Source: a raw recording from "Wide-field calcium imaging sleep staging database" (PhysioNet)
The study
A collection of live widefield GCaMP recordings from 12 mice, made at 16.81 Hz and scored by the authors in 10 s epochs as wake, NREM sleep, REM sleep or artefact, so that cortical calcium activity can be related to sleep-wake state.

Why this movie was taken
It is one minute from mouse Ms10, one recording of many and not chosen for what it shows. The excerpt was meant to include a change of state if the file had one; the authors scored all six epochs as awake. The view is the whole dorsal cortex, front apparently up, in a single panel; outside the brain is black. GCaMP reports calcium, a proxy for neural activity; single cells are not resolved. Grey level is change from baseline: mid-grey is baseline, white +3.3%, black -3.3%, with one contrast throughout. The whole-brain mean appears to have been removed, so shared slow waves are hidden and regions can look opposed. The 504 frames cover 0 to 60 s (about 0.12 s apart), each the mean of two, enlarged 4-fold. Spatial scale is not recorded, and no stimulus or treatment is mentioned.

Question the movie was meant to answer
How does calcium signal vary across the dorsal cortex over this minute, where and how fast, and does its pattern change with the scored state?

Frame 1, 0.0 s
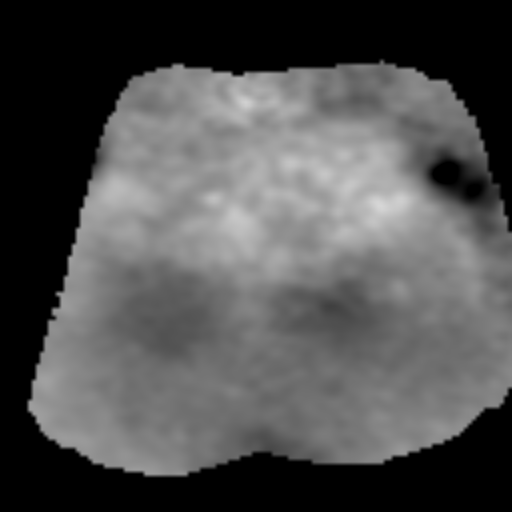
The dorsal cortex is a sheet of interconnected areas: motor areas in front, somatosensory and parietal areas behind them, and visual and retrosplenial areas at the back. Spiking and synaptic input let calcium into neurons, and GCaMP reports the pooled rise, probably much of it from superficial cell bodies and neuropil. Callosal fibres and shared thalamic input tend to make matching areas of the two hemispheres act together. Known from other work, wakefulness brings fast, shifting regional patterns tied to movement, whisking and arousal, whereas NREM sleep brings large slow waves. Here all six epochs are scored awake, so the minute probes variation within wake, not a transition.

At this moment the cortex is split front to back. Frontal and central territory, probably motor and anterior somatosensory cortex, sits modestly above baseline, while a patch on each side of the midline farther back, probably parietal or posterior somatosensory cortex, lies below it. This rough mirror symmetry suggests bilateral coordination. With the mean removed, the posterior patches may be only less active than the rest, not suppressed. Two sharp, saturated lows at one anterolateral edge lack a partner and are more likely a vessel or window defect than neuronal silence. One frame cannot reveal behaviour or direction of change.

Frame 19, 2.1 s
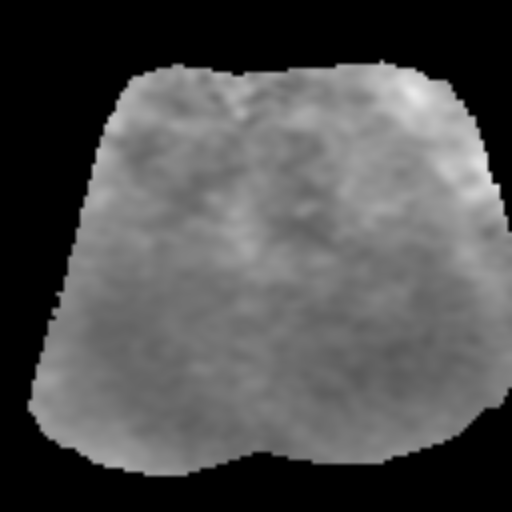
The cortex gives up its front-to-back split within about a second, passes through a nearly uniform state and then builds a weaker, different pattern. Both parietal/posterior somatosensory patches return toward baseline together by 0.7 s, which supports shared bilateral drive, while the central and motor surplus fades over roughly 0.4 to 1.1 s. That fall could reflect calcium clearance and GCaMP unbinding after firing drops, so the neurons may have quietened sooner.

From about 1.8 s the anterolateral rim rises, much more on one side, and broad posterior-lateral cortex dips modestly on both sides. The rise could be frontal or orofacial sensorimotor activity, but the rim is also where vessels and brain motion leak in, and mean removal could exaggerate the dip. The two sharp lows vanish by about 1.1 s and their neighbourhood then brightens, so my fixed-defect reading was wrong; a transient blood-volume, motion or processing effect is likelier. Such turnover within seconds fits wake, without proving it.

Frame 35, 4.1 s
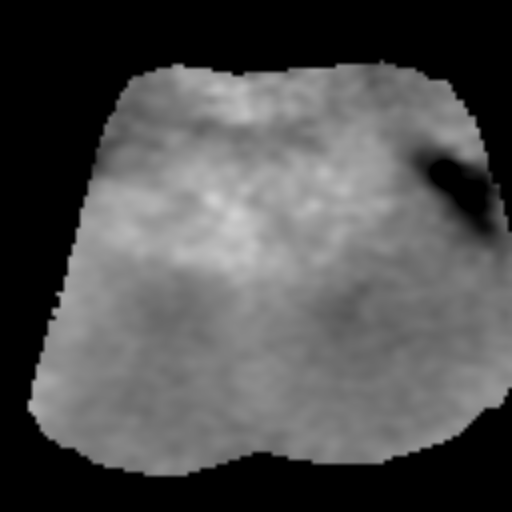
The cortex returns to a front-to-back split much like the opening one. Central cortex, probably motor and anterior somatosensory, climbs slowly from about 3.1 s and then brightens clearly between 3.7 and 4.1 s, more in the hemisphere opposite the deep low. Parietal patches on both sides now sit slightly below baseline. The recurrence suggests a preferred network pattern, perhaps sensorimotor circuits recruited by a movement, though no behaviour is recorded and mean removal could create part of the opposition.

The anterolateral surplus peaks around 2.5 to 2.7 s and fades before the central rise is strong, so the two look separate. The saturated low then returns at that edge, faint from about 3.5 s and beyond -3.3% by 4.1 s. Its speed, depth and sharp border favour motion or a vessel or window effect over neuronal silence. The opposite edge also darkens weakly, so it is not wholly one-sided. Having coincided with the split twice, both may follow body movement.

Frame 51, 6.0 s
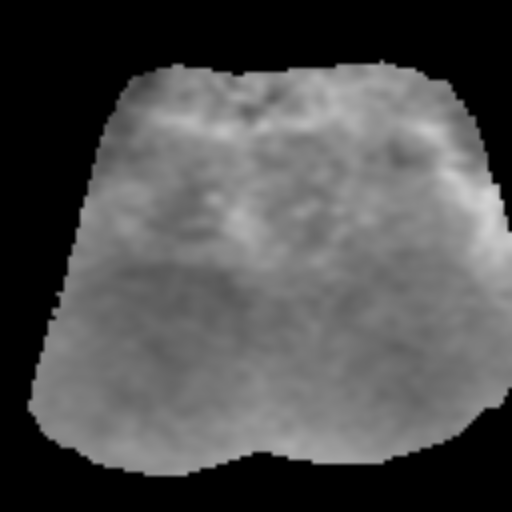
The cortex again lets its sensorimotor surplus go, and the lateral edge repeats its earlier swing. Central cortex stays above baseline until about 4.7 s, with the excess extending into lateral, probably somatosensory, cortex opposite the deep low. It then fades between 5.0 and 6.0 s, leaving a small patch near the midline. Firing there probably eased, with indicator decay lagging behind. The parietal areas uncouple somewhat: one patch weakens by about 5.4 s, while the one opposite the deep low broadens and deepens, so bilateral drive is not the whole story.

The low is largest around 4.4 to 4.7 s, collapses by 5.4 s, and gives way to a bright rim by 6.0 s. This second low-then-bright sequence weakens my reading of the rim surplus as orofacial activity; both phases may be one motion, blood-volume or filtering effect. A narrow frontal band also turns from dark to bright, perhaps a vessel shifting or changing its blood content.

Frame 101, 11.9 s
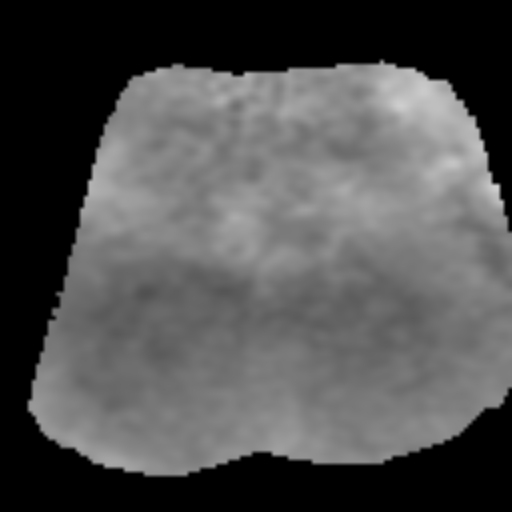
The cortex keeps returning to its front-to-back split, but an abrupt, movement-like disturbance now interrupts it and a frontal low follows. Parietal areas on both sides fall together by 6.9 s, so the uncoupling I noted was brief, and a moderate split lasts until about 9.1 s. Within the next 0.2 s the rim plunges by nearly 3% while frontal cortex on both sides jumps by about half a percent. The rim falls faster than calcium clearance or blood volume should allow, so displacement by a body movement is likelier there; the frontal rise could include motor firing.

Frontal, probably motor, cortex falls below baseline on both sides from about 9.5 s. It reaches -1.2% on the deep-low side near 10.3 s, stays much shallower opposite, and has largely recovered by 11.9 s. Motor activity may have dropped about a second after the movement, but the deeper patch is streaked, so blood volume or vessel motion probably contributes. Parietal areas are nearly at baseline by 9.9 s, then sink into a broad bilateral low by 11.9 s as central cortex rises modestly, which fits shared callosal or thalamic drive, with mean removal adding contrast. The rim low again came during a split and rebounded bright, so their loose link stands.

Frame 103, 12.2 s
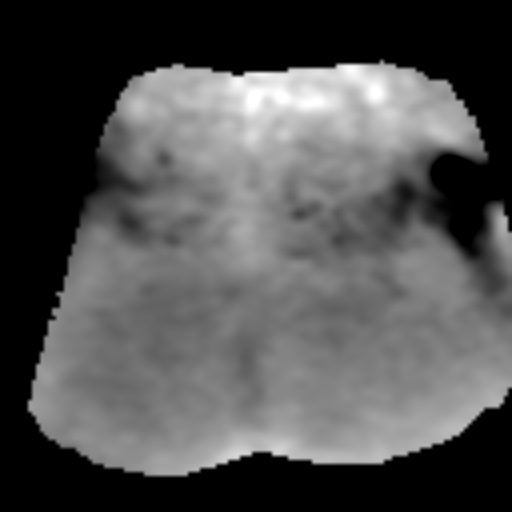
The mouse probably makes an abrupt movement here, and the brain and its vessels shift under the window. Within about 0.1 to 0.2 s the frontal cortex jumps above baseline, past +3.3% on one side, while streaked lows cut across anterolateral cortex in both hemispheres. A narrow dark line also appears along the posterior midline, where the superior sagittal sinus runs, and fades by 12.2 s. Sharp, vessel-like features arriving together suggest displacement or a blood-volume change rather than a neuronal wave.

Motor cortex may be firing too, since GCaMP can rise this fast. But the lateral frontal surplus drops sharply by 12.2 s as the brightest signal moves toward the midline, probably faster than indicator decay allows. The deep lateral low meanwhile enlarges. The parietal low softens, perhaps partly through mean removal.

The low's clear counterpart on the opposite edge corrects my opening claim that it has no partner, and favours whole-brain motion over a local defect.

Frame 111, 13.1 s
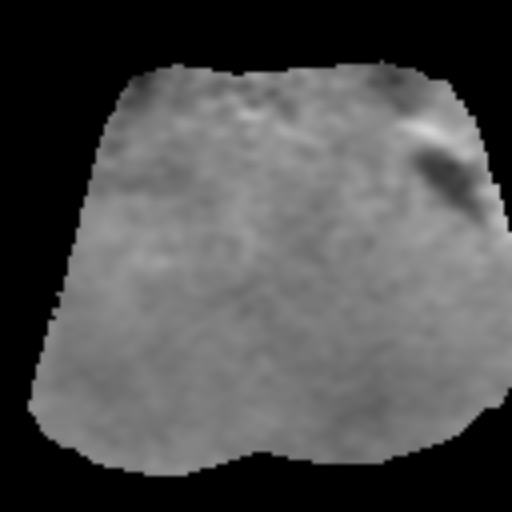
The cortex settles after the disturbance, in two phases that probably have different causes. Until about 12.5 s, signals reverse between frames: the streaked lateral lows nearly vanish by 12.3 s and partly return, while the posterior midline rim dims and brightens again. GCaMP is unlikely to clear that fast, so the brain was probably still shifting. From about 12.6 s the change is smoother. Frontal and central sensorimotor cortex fades while the parietal lows ease, leaving most of the cortex near baseline by 13.0 to 13.1 s; this pace could reflect firing that subsides as indicator calcium clears, though mean removal links the two regions.

The deep anterolateral low outlasts its counterpart, then shrinks rapidly after 12.8 s and is only partly below baseline by 13.1 s. I should therefore limit my whole-brain motion reading to the streaks: this edge probably adds a local effect, perhaps prolonged tissue displacement, since such an abrupt recovery seems fast for blood volume. Small frontal-edge lows emerge on both sides, with no clear neural cause.

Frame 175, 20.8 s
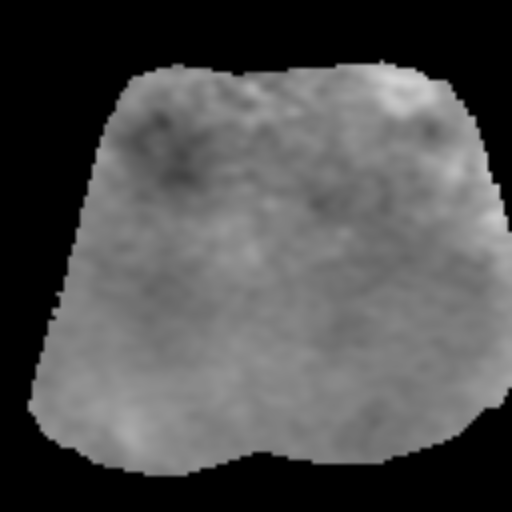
The cortex goes back to its slower regional cycle, but three more movement-like disturbances break into it. After the low, the rim saturates bright by 14.4 s while central sensorimotor cortex sinks on both sides, to about -0.7% on the deep-low side and -0.5% opposite by 14.9 s. Firing may ease there, though a bright rim can pull other areas down through mean removal. At 15.1 s the rim drops from about +2.6% to near baseline within 0.2 s as streaked lows cross central cortex in both hemispheres. Similar streaks with frontal brightening come at 16.7 and 17.9 s. Each streak pattern weakens within about 0.1 to 0.2 s, too fast for calcium clearance, so vessels were probably displaced. The slow rebound still favours blood volume or filtering, but displacement cut it short.

Frontal cortex stays modestly above baseline after the second disturbance, with parietal dips on both sides by 16.9 s and a clearer split by 19.4 s, which fits shared callosal or thalamic drive with mean removal adding contrast. From about 20 s a frontal patch, probably motor cortex, falls to about -0.75% in the hemisphere opposite the deep low, with only a weak, more medial low on the other side. That lopsidedness suggests uneven motor activity or a local vascular signal.

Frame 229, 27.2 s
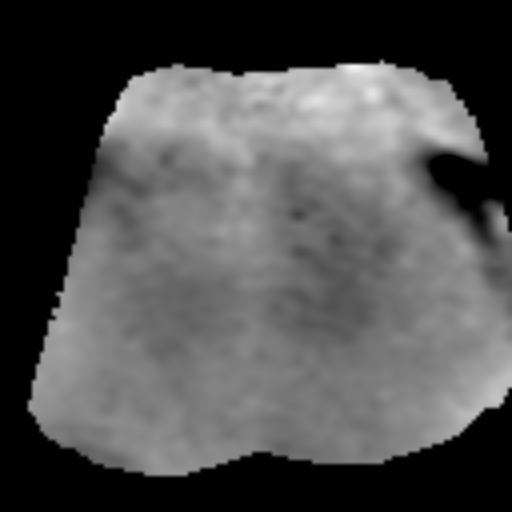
The cortex passes through weak, one-sided patterns and three more abrupt disturbances, the last of which brings a strong front-to-back contrast, probably with a movement. At 21.4 s the rim plunges from +0.4 to -2.5% within about 0.2 s, frontal cortex jumps on the deep-low side and streaked lows cross central cortex. The rim then saturates bright by 22.9 s and fades by 25.0 s, the same low-then-bright order as before.

Between disturbances, frontal, probably motor, cortex opposite the deep low recovers by 21.8 s, dips again by 24.0 s and has nearly gone back by 26.1 s. Both parietal areas reach about -1% near 23.3 s. The one opposite the deep low then returns to or above baseline from 24.2 s while its partner stays near -0.5%, so local activity or blood volume adds to shared drive.

At 25.8 s the rim falls to about -2% with hardly any frontal change, and it has nearly recovered by 26.8 s. It plunges a second time at 27.1 s, now with a counterpart opposite, while frontal cortex on both sides jumps to over +1% and parietal areas lie low. Motor firing could contribute, but streaks and small dark spots in central cortex suggest displaced vessels. Rim and split therefore often share a movement, but the rim can also swing alone.

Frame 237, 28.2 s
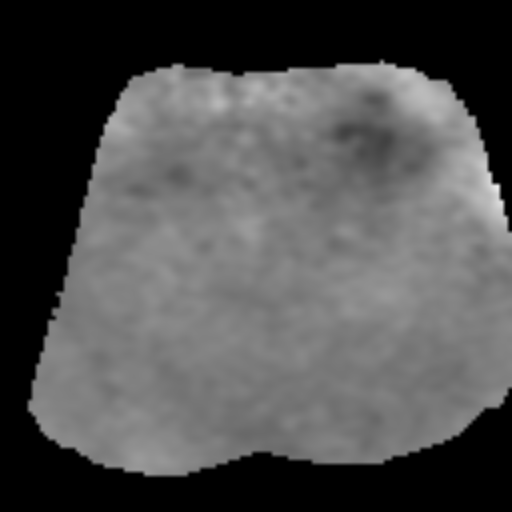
The cortex leaves the strong split within about 0.7 s and swings into its frontal-low pattern. Frontal brightness begins to fade by 27.6 s, while the parietal low on the deep-low side contracts to a compact patch, then fades with its partner by 28.0 s. This fits motor firing easing as indicator calcium clears, with mean removal linking the two. The small central dark spots vanish early, as expected if displaced vessels settled.

From 27.7 s, frontal, probably motor, cortex on the same side sinks below baseline and deepens through 28.2 s, with only a weak, more posterior low opposite. Clearance alone should not take it below baseline, so firing may have dropped. Alternatively, blood volume rising about a second after activity could absorb fluorescence, which would suit the patchy, branching low.

The lateral low collapses between 27.3 and 27.8 s and rebounds bright by 28.2 s. Ending almost with the split strengthens their loose movement link, though the rebound still suggests blood volume or filtering.

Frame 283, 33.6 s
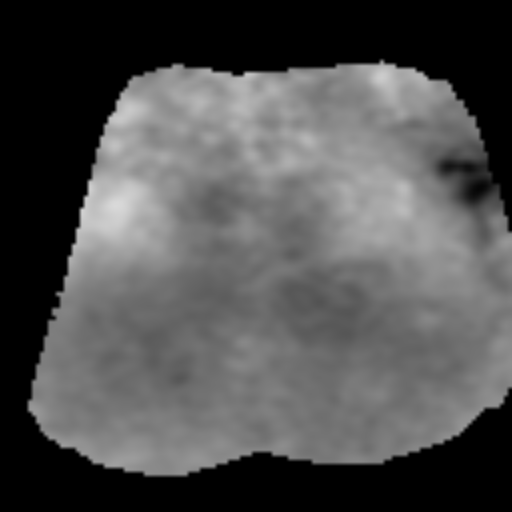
The cortex completes its frontal-low phase, rebuilds the front-to-back split and then, after another movement-like disturbance, recruits lateral sensorimotor cortex. At 28.7 s posterior, probably visual, cortex dips briefly on both sides, to about -1.0 and -0.7%, and half recovers by 29.0 s; smooth and mirrored, it fits shared drive. The frontal low meanwhile spreads into a weaker, broader dip on both sides by 29.9 s, which includes central cortex, and has mostly eased by 30.9 s. Reduced motor activity or a delayed blood-volume rise could do this.

Parietal lows and a mild central surplus return by 31.8 s and persist through 32.7 s. At 33.3 s curved, streaked lows cross central cortex in both hemispheres and a dark line appears along the posterior midline, largely gone 0.1 s later, as displaced vessels would behave. Lateral patches then climb over successive frames, to about +1.6% opposite the deep low and +1.0% on its side by 33.6 s, while medial central cortex dips. Mirrored, smooth and outlasting the streaks, they probably report forelimb, whisker or orofacial somatosensory neurons recruited by the movement or by touch, although mean removal limits the reading.

The rim stays bright for about two seconds, which suits slow blood volume or filtering, and drops again with the disturbance.

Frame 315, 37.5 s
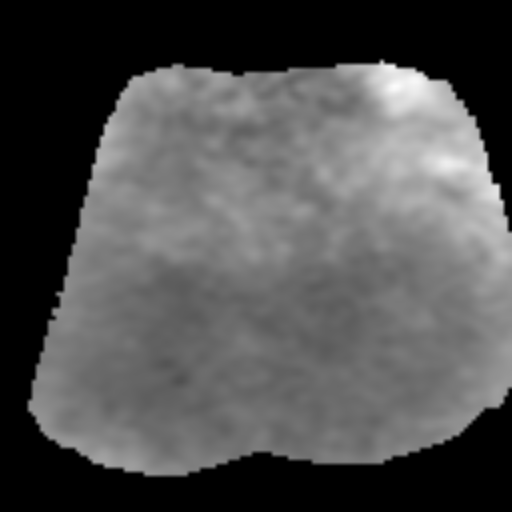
The cortex ends its lateral sensorimotor response and, after a further abrupt step, holds a one-sided frontal surplus for more than two seconds. The lateral patches peak at 33.8 s, near +2.0% opposite the deep low and +1.5% on its side, then lose about half their signal within roughly 0.2 to 0.4 s, as expected if a brief bilateral recruitment ended and indicator calcium cleared. The saturated low fades with them, so shared motion or blood volume could contribute.

At 34.5 s anterolateral frontal cortex on the deep-low side jumps from about +0.7 to +1.5% in a single frame, with a sharp border and a small low beside the rim. Such an onset suggests another displacement, perhaps with motor firing. The surplus then holds near +1.4% as a broad, smooth band until about 36 s, only weakly matched opposite. Streaks do not last that long, so sustained lateral motor or orofacial activity regains some weight, although blood volume or filtering could also hold a signal up. By 37.5 s it has narrowed to a frontal-edge patch and a small bright spot where the low had been, which suggests a local rebound.

The parietal-posterior low is deeper on that side at first, then more balanced by 36.9 s; mean removal may contribute.

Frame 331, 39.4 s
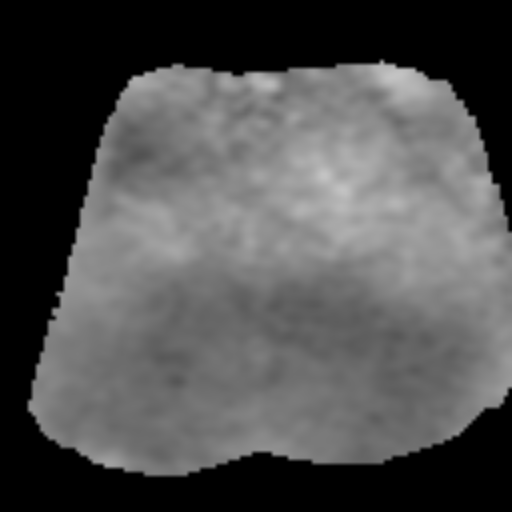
The cortex shifts its surplus from the anterolateral front to central areas, rebuilding the front-to-back split over about a second. In the deep-low hemisphere, the lateral band fades gradually and the frontal-edge patch follows after about 38.4 s. The small bright spot persists there until 38.4 s, then weakens by 39.0 s. That spot outlasting its surroundings favours a local vessel or rebound effect, whereas the broader fade could be activity ending as indicator calcium clears.

Central cortex, probably motor and anterior somatosensory, brightens by 39.0 to 39.4 s, more in that hemisphere but extending across the midline. Behind it the parietal low spans both sides and gains a sharper front border, so shared drive again seems likely, with mean removal adding contrast.

The opposite anterolateral cortex drops below baseline from 38.8 s and deepens. The usual saturated low is absent, showing that the two edges can change separately; reduced motor activity, blood volume or slight motion could explain this dip.

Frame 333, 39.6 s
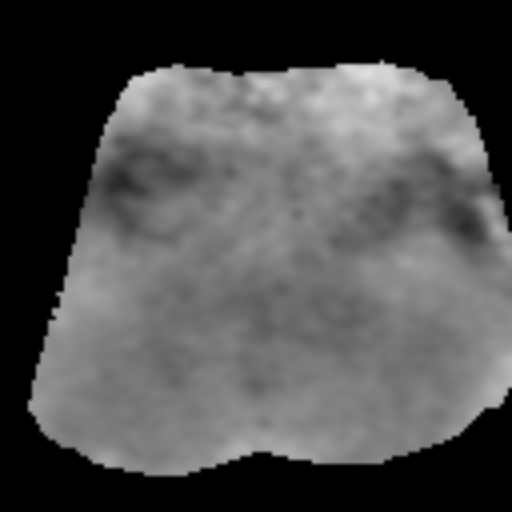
The mouse probably makes another abrupt movement, shifting the brain and its vessels much as at about 12 s. The split is almost unchanged at 39.5 s, apart from a slightly wider low in anterolateral cortex opposite the usual deep-low edge. About 0.1 s later, streaked, curved lows cut across anterolateral cortex in both hemispheres, and the frontal cortex jumps above baseline, more on the deep-low side.

Central sensorimotor cortex loses its surplus in that same step, probably too quickly for GCaMP to release its calcium, so displacement and mean removal are likelier than firing simply stopping. The parietal lows soften too, perhaps through the same mean removal. Frontal motor cortex may be firing with a movement, since indicator rise can be this fast, but the vessel-like lows make that hard to separate.

The two edges now darken together, so their separation at 39.4 s was brief; the earlier one-sided dip could be a smaller or slower precursor, or unrelated.

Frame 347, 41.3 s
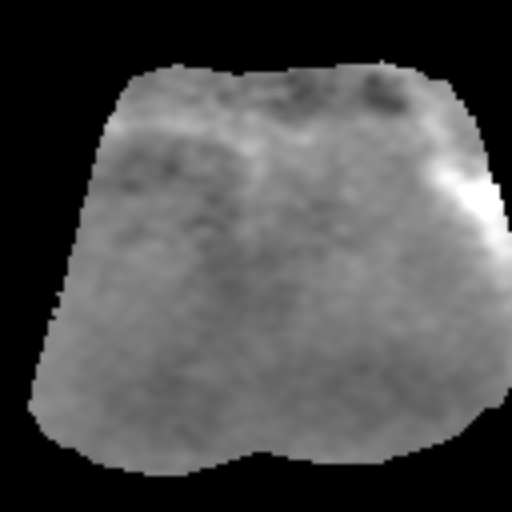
The cortex passes through the movement-like disturbance and into its frontal-low pattern within about 1.5 s. The frontal surplus shifts toward the midline and persists from 39.8 to 40.4 s, then fades by 41.0 s. This smoother course lends some support to motor firing followed by calcium clearance. Small dark streaks in central cortex on both sides over the same period suggest that vessels were still displaced, so the two signals remain mixed. The parietal low nearly disappears by 40.2 s.

The lateral low saturates by 39.8 s, shrinks by 40.7 s and reverses by 41.0 s, exceeding +3.3% at 41.3 s. Its shallower counterpart fades gradually without a bright rebound. That difference favours local displacement, perhaps with a filtering overshoot, over neural activity.

A small frontal low appears beside the surplus by 40.2 s and is joined by a medial one by 41.3 s. Motor firing may be falling, but blood volume or residual displacement could do this. Posterior, probably visual, cortex also dips weakly on both sides.

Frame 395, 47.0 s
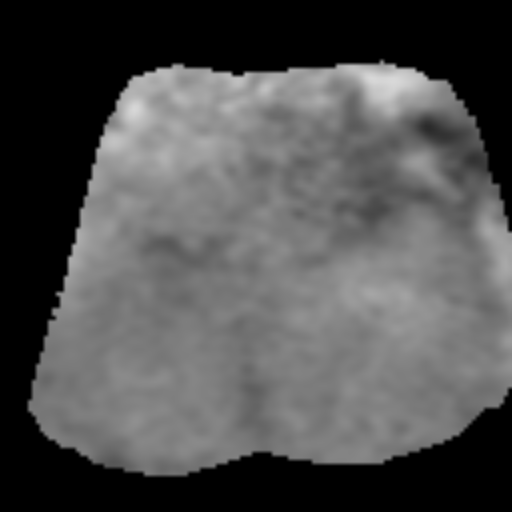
The cortex goes through a deep central low on both sides, then the deep-low hemisphere's frontal cortex enters its longest frontal-low phase yet. Medial frontal cortex falls to about -0.9% near 42.2 s and recovers by about 44 s. Central, probably sensorimotor, cortex sinks smoothly from 41.5 s to about -0.9% on the deep-low side and -1.0% opposite at 42.9 s, where it spreads back toward parietal cortex, then climbs above baseline within a second. Smooth and bilateral, it probably includes reduced firing after the movement, though a delayed blood-volume rise could look similar and the saturated rim may exaggerate it through mean removal.

The rim stays bright through 45.1 s with a brief dip near 43 s, then fades, which makes slow blood volume or filtering likelier than the local displacement I favoured at 41.3 s. From about 44.1 s lateral frontal cortex on its side falls, reaching -1.2% near 45.9 s, while opposite frontal cortex only dips weakly at its edge. Motor activity may be falling unevenly, or blood volume rising locally.

At 47.0 s, in one step, the low turns streaked and reaches back toward central cortex, opposite frontal cortex jumps above baseline and a dark line appears along the posterior midline. This is probably another displacement, so that opposition says little about uncoupled motor areas.

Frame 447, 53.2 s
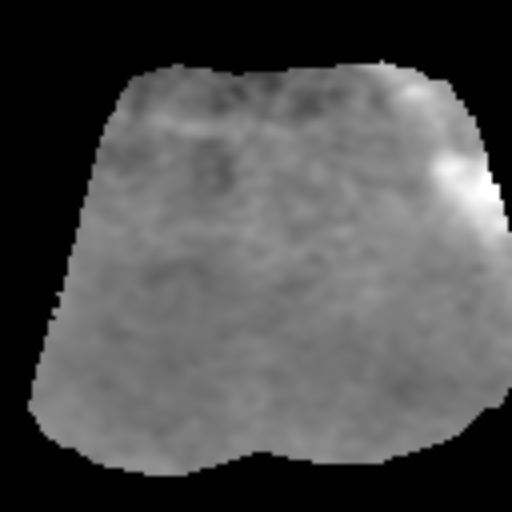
The cortex lets its long frontal low go, briefly rebuilds a weak front-to-back split, then goes through another movement-like disturbance. Frontal cortex on the deep-low side recovers by 49.0 s, when both parietal areas dip, more in the opposite hemisphere, before easing by 50.1 s.

By 51.2 s, frontal cortex on both sides is above baseline, curved, streaked lows cross both hemispheres, and the posterior midline line near the sagittal sinus returns. Motor cortex may be firing, but these features again suggest displaced brain and vessels. The parietal areas stay near baseline, so this disturbance does not need a concurrent strong split.

The frontal surplus has gone by 52.1 s, when lateral frontal cortex on the deep-low side is already low, and patchy frontal lows lie on both sides of the midline by 53.2 s. They extend well into the hemisphere opposite the usual one, so a fixed one-sided defect cannot explain them all; reduced motor firing or delayed blood volume could. The lateral low narrows, then rebounds past +3.3%, again favouring blood volume or filtering.

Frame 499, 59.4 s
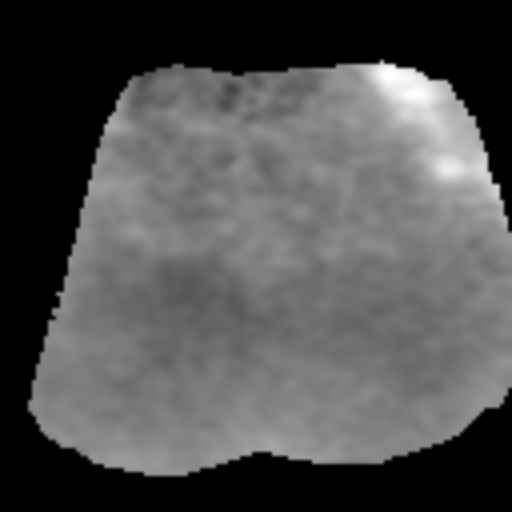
The cortex ends the minute in one-sided patterns, shaped by two more abrupt disturbances, that give way to a weak front-to-back split. At 54.6 to 54.8 s a dark line runs along the posterior midline and the rim plunges to about -2.5%, again as displaced vessels and tissue would look. Most cortex is near baseline by 55.2 s. Frontal, probably motor, cortex on the deep-low side then sinks by 55.5 s and eases by about 57 s, while parietal and then posterolateral, probably visual, cortex dips in the opposite hemisphere.

At 57.5 s the rim drops once more, close to saturation at its centre, in a smaller disturbance. Immediately afterward a broad lateral patch in the opposite hemisphere climbs, from near baseline to +1.2% at 58.1 s, with no partner, and fades over about a second. Smooth, away from the unstable rim and slower than the streaks, it is among the likelier neuronal signals, perhaps whisker or limb somatosensory cortex receiving one-sided input during a movement.

Parietal lows then return on both sides, deeper in that hemisphere. The rim and frontal edge brighten by 59.4 s after the 57.5 s low, so a rebound through blood volume or filtering can explain the rim, though orofacial activity remains possible. Since all epochs are wake, these patterns cannot show a state effect.

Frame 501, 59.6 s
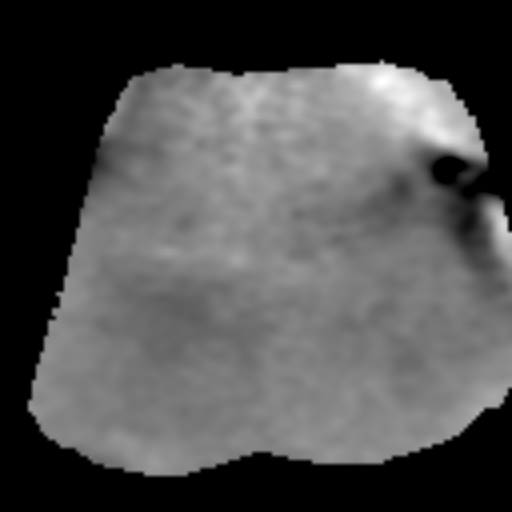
The mouse probably makes yet another abrupt movement, again shifting the brain and its vessels. By 59.5 s the frontal edge saturates on the deep-low side while streaked lows cut across anterolateral cortex behind it, and a dark line appears near the sagittal sinus. About 0.1 s later that line has gone, the streaks have weakened, and the bright rim spot has plunged past -3.3% beside a bright sliver; the opposite edge darkens weakly. Such a reversal is too fast for calcium clearance or blood volume, and the paired light and dark edges suggest a displaced boundary. I should therefore restrict the blood-volume or filtering explanation to the slow rebounds; displacement better explains this low's onset.

Medial frontal cortex also rises modestly, which could include motor firing. The parietal lows soften, perhaps through mean removal. Only a weak split preceded this disturbance. A strong one came before those at 12 and 39.6 s, but several others, including 15.1, 21.4 and 51.2 s, had little or none, so a split is neither required nor a reliable sign that a movement is coming.

